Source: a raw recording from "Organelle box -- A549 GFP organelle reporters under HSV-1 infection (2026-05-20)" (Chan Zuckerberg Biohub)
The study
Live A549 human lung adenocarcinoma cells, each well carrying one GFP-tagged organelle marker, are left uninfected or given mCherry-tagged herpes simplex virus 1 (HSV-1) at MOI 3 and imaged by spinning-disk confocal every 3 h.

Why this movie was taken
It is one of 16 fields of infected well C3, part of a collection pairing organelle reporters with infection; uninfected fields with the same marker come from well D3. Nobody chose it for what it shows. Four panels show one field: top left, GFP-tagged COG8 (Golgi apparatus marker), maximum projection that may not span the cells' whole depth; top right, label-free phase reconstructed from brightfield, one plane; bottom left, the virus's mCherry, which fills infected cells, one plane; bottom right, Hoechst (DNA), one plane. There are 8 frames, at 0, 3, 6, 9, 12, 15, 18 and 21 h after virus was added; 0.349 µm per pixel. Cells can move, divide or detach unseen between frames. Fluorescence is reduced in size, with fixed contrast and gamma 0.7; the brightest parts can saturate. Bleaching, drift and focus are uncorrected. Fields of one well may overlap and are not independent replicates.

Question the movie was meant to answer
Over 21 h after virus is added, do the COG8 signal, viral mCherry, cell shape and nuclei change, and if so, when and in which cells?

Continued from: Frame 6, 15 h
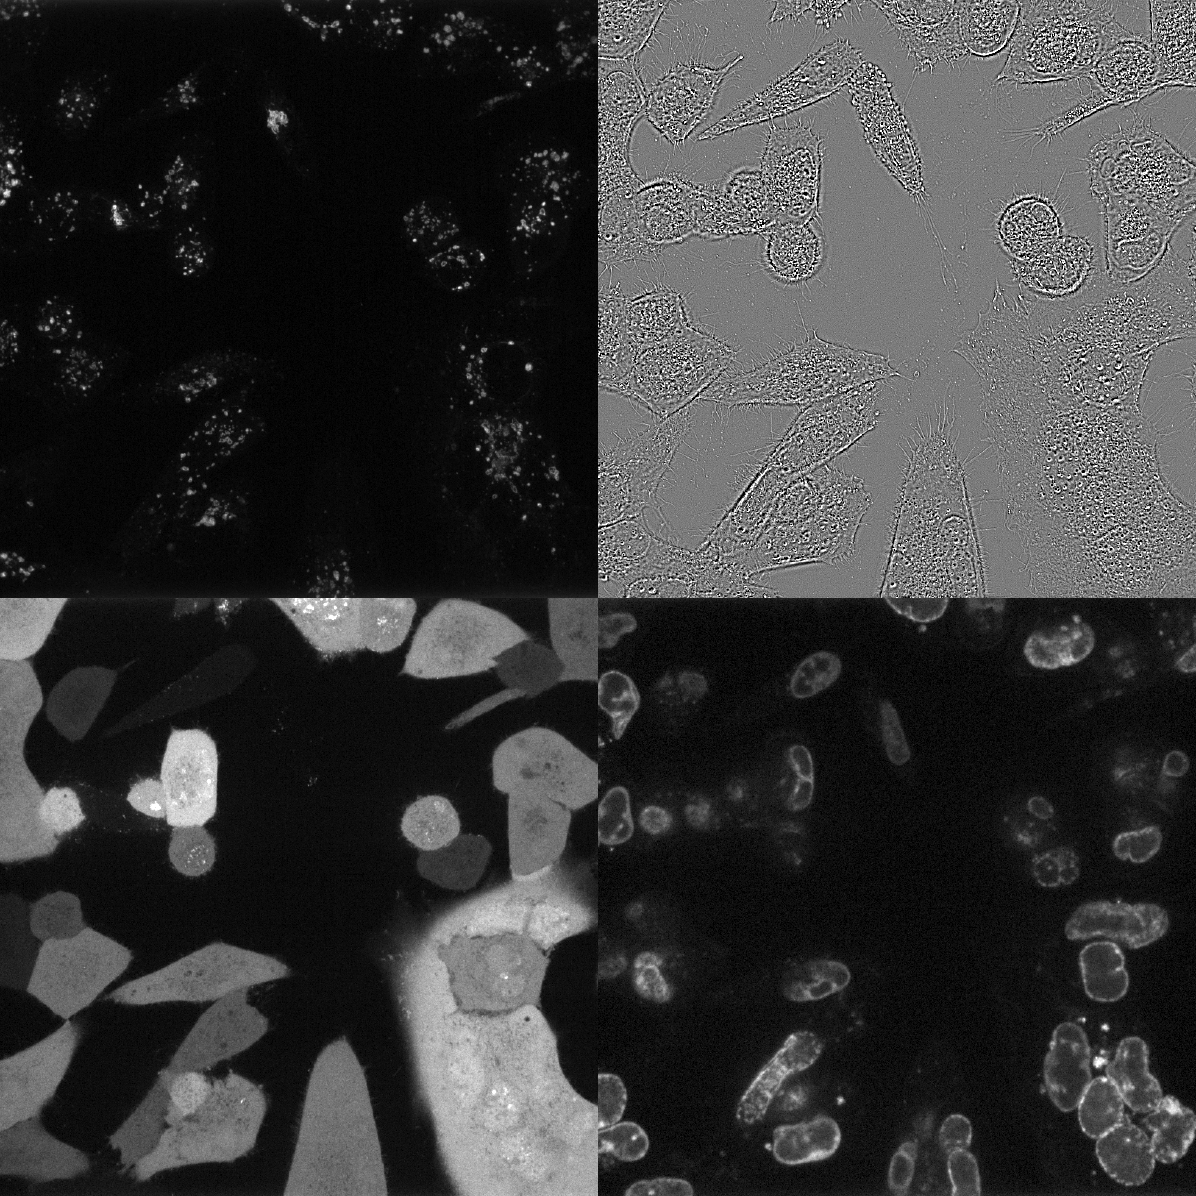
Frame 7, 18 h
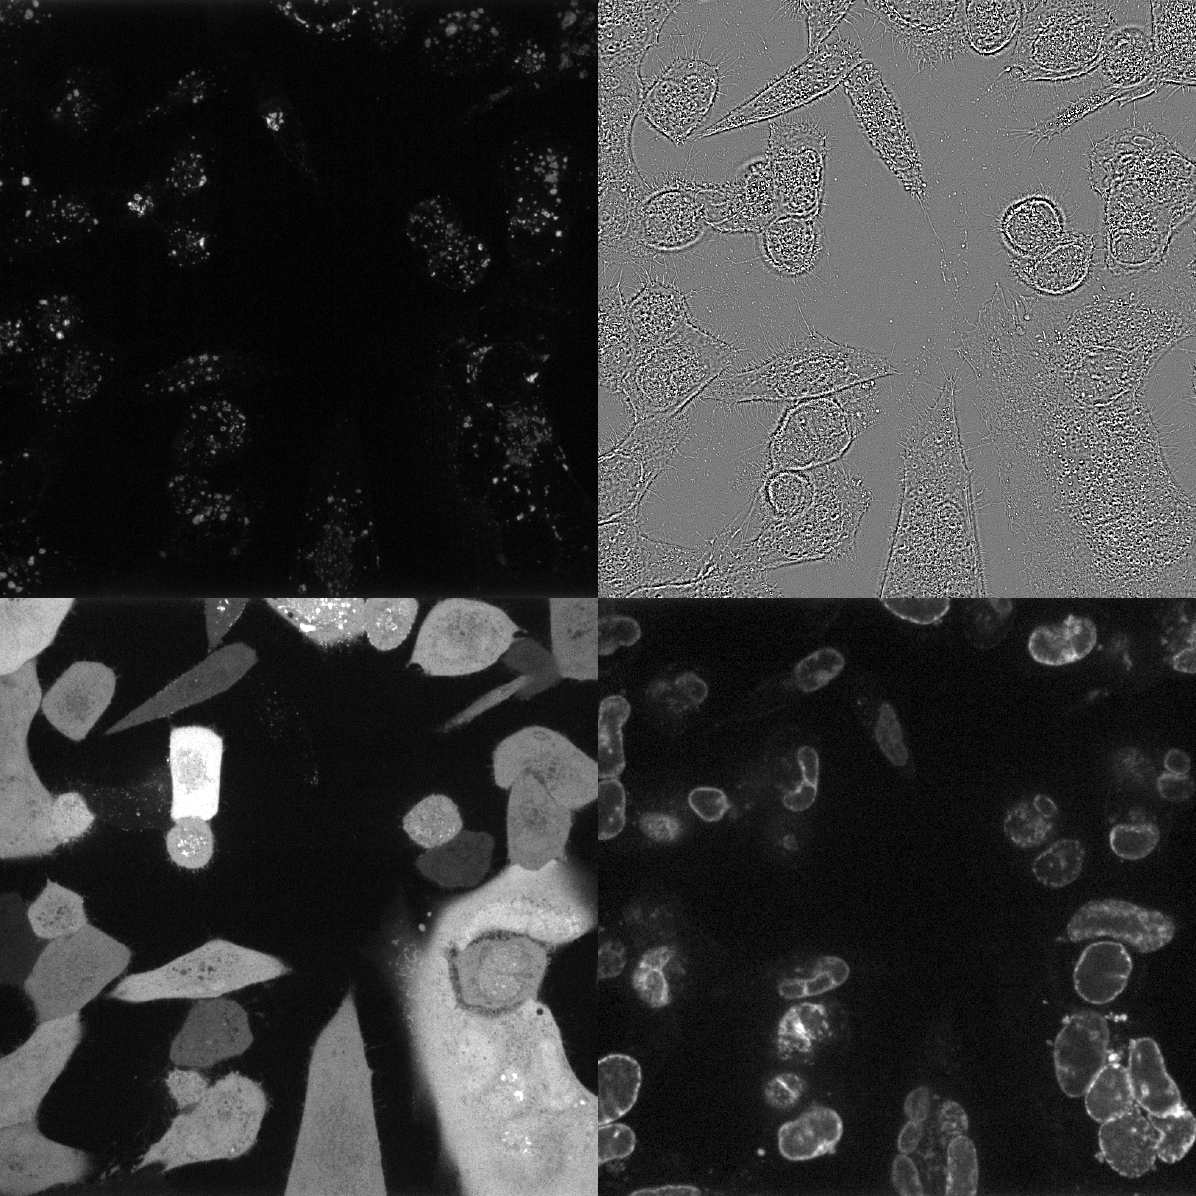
Late infections are now maturing unevenly, and only one cell in view still lacks a diffuse viral signal. At the upper left, the recently infected cell and neighbouring spindle are much brighter, probably from accumulating viral protein; the former has withdrawn its long process. The gap's holdout keeps compact COG8, though it now carries more mCherry puncta.

A cell beside the brightest one also keeps compact COG8, but it is not clearly uninfected: weak mCherry, present since 9 h, ends sharply at its edges, and its nucleus, back in focus, shows a chromatin rim around a Hoechst-poor interior. It may be a weakly expressing infection in which nuclear change has outpaced Golgi dispersal, although overlap with a positive neighbour could add signal. The small round positive cell between these two has lost most of its mCherry while a rounded body remains in its place, as a leaking, dying cell might; transfer to a neighbour or a shift out of focus is possible.

The spindle crossing the first infected cell has rounded, with finely scattered COG8 and coarse chromatin clumps. The first infected cell's nucleus is visible again, small and barred, so its earlier loss of focus did not mean detachment. At the lower edge, the multinucleate wedge has pushed its tip about 15 µm farther into the gap. In the large syncytium, the bypassed cell stays unfused behind a widening mCherry-poor rim, possibly as it contracts.

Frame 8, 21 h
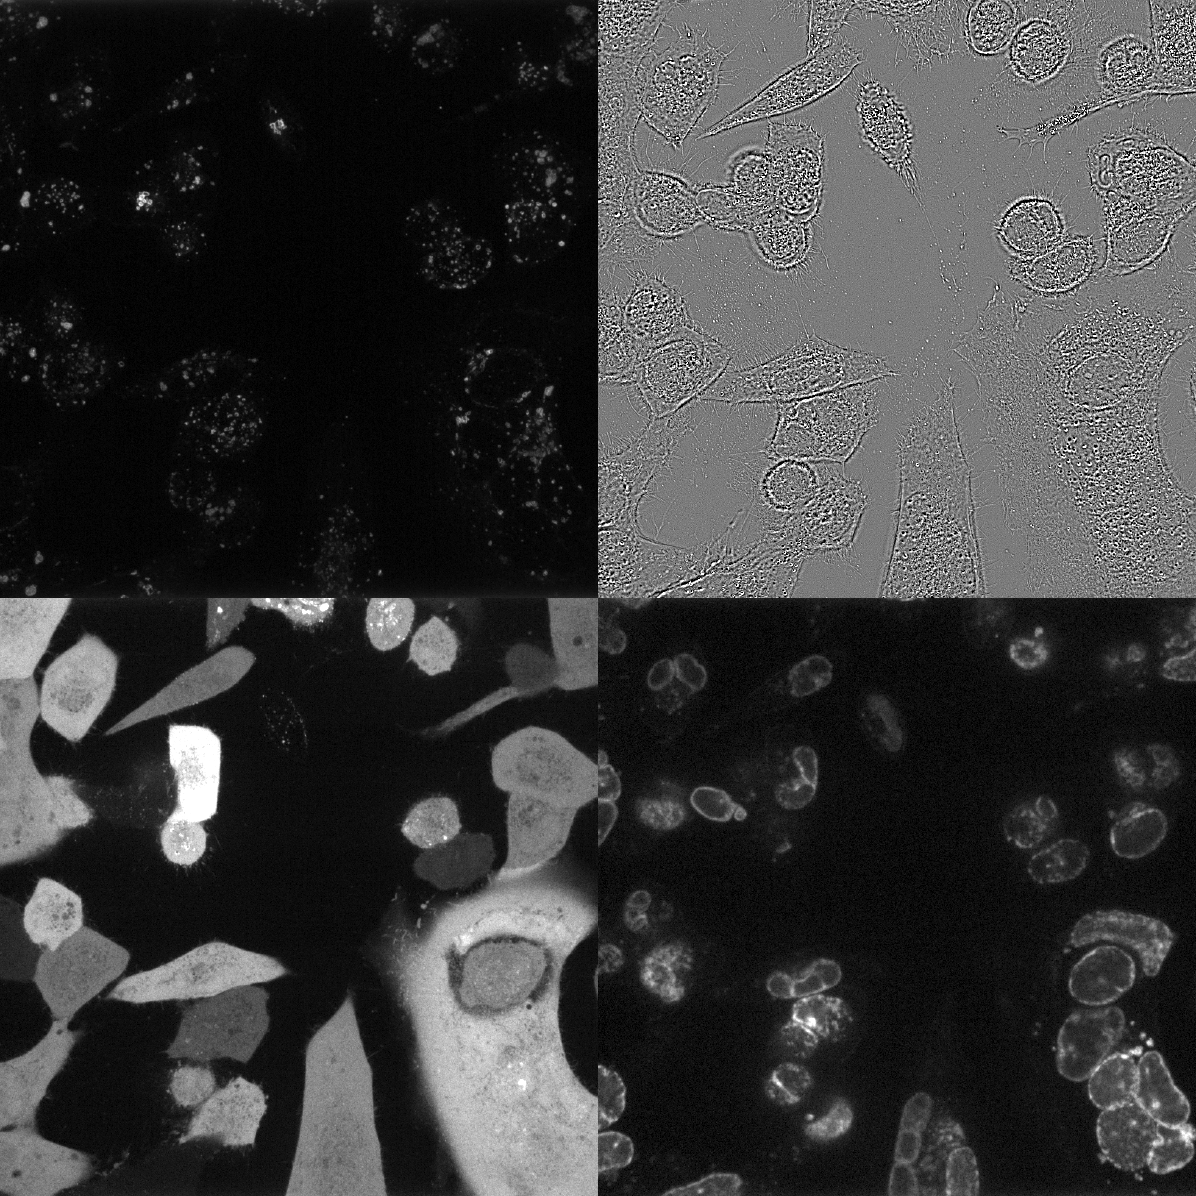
Late infection continues to reshape cells in both directions. At the upper right, a broad mCherry-positive cell has rounded into a small body, its nucleus shrunken and coarsely clumped. The positive cell beside the first infected cell has also contracted, its chromatin now compact and crescent-shaped, which suggests terminal injury. In contrast, the upper-left cell and the spindle that had rounded over the first infected cell have both respread. The latter keeps finely scattered COG8 and clumped chromatin, so regaining shape does not restore its Golgi or nucleus.

The large syncytium's bypassed neighbour has become rounder inside a wider mCherry-poor rim, still unfused, while a syncytial nucleus now curves around it, probably molded by crowding.

Two cells keep compact COG8 at 21 h. The gap's cell, with mCherry puncta but no clear diffuse signal, has shortened markedly, showing that contraction can occur without Golgi dispersal. The other, beside the brightest cell, is weakly mCherry-positive with a rimmed nucleus that has acquired small attached bodies, so weak expression and chromatin change can also occur without dispersal. Across the field, dispersal accompanies strong viral expression more closely than it does cell shape.

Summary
HSV-1 converts an epithelial sheet into a patchwork of infected cells, each on its own schedule. At 0 h most A549 cells kept COG8 in a compact juxtanuclear Golgi and were spread around a small gap. One cell clearly expressed mCherry by 3 h, a scattered minority did by 6 h, about four in five in-focus nuclei lay in positive cells by 12 h, and nearly all did by 15 h. Slow primary infection and cell-to-cell spread could both contribute.

As expression rose, cells dispersed COG8 into puncta. Their nuclei developed Hoechst-poor hollows and chromatin rims from 6 h, consistent with viral replication compartments displacing host chromatin, which other live imaging finds to be concurrent (PMC6832731). Cells withdrew and widened the gap from about 7% of the field at 3 h to 23% at 12 h, yet several rounded cells later respread. At the lower right, a probable syncytium of about five nuclei formed by 6 h; its COG8 passed from looping strands through rings to puncta, and its nuclei crowded together. A multinucleate wedge at the lower edge was a possible second one by 12 h. By 21 h some infected cells had shrunken, clumped nuclei, while two cells kept compact Golgi: one without diffuse mCherry and one weakly positive.

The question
The movie answers it partly. All four features changed. mCherry appeared at 3 h and was widespread by 12 h. COG8 dispersal and nuclear remodelling were clear in some cells at 6 h and in most infected cells by 12–15 h. Separate COG8 spots rose from about 90 to 330, but stayed near 95–140 at the start and end of two uninfected fields, where Golgi remained mostly compact and gaps closed by 9–12 h. This links the changes to infection. Total COG8 signal fell about 70% here and in a second infected field; it fell 29% in one uninfected field and rose in the other, so bleaching alone is unlikely, leaving thin dispersal, protein loss or cell loss.

However, some contracted cells loosened COG8 before clear mCherry, one of them at 3 h, and one weakly positive cell kept it compact, so threshold and order are unresolved. In fibroblasts Golgi fragmentation is a late step (PMC7948757). Shape varied: cells contracted, respread or stayed flat. Three-hour gaps, one well per condition and single-plane mCherry prevent firm timing or causation.

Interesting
1. A cell within the syncytium was dimly positive by 6 h, brightened on its own and stayed sharply bounded, and an mCherry-poor rim widened around it by 21 h. It may resist fusion or have contracted from its neighbours. I am confident of the boundary, not its cause. Membrane labelling, photobleaching across the boundary and staining for viral glycoproteins and their receptors would test this.

2. The syncytium's Golgi formed loops and rings before puncta. This could mean ribbon swelling and unlinking, or merging Golgi from several cells. Confidence is moderate, from one territory. Imaging every few minutes with cis- and trans-Golgi markers, with and without a fusion block, would distinguish them.

3. Two cells kept compact COG8 in different states. The gap's holdout gained mCherry puncta from 15 h, about nine and then more than twenty, without clear diffuse signal; it may have bound or engulfed infected-cell debris while escaping productive infection. The other had weak, sharply bounded mCherry from 9 h and a rimmed nucleus by 18 h, perhaps a slow or stalled infection. Confidence is low for both causes. Z-stacks, lysosomal labelling, viral-genome FISH and staining for immediate-early protein and interferon-induced genes would test this; in fibroblasts, antiviral programs arise in rare abortively infected cells (PMC6570482).

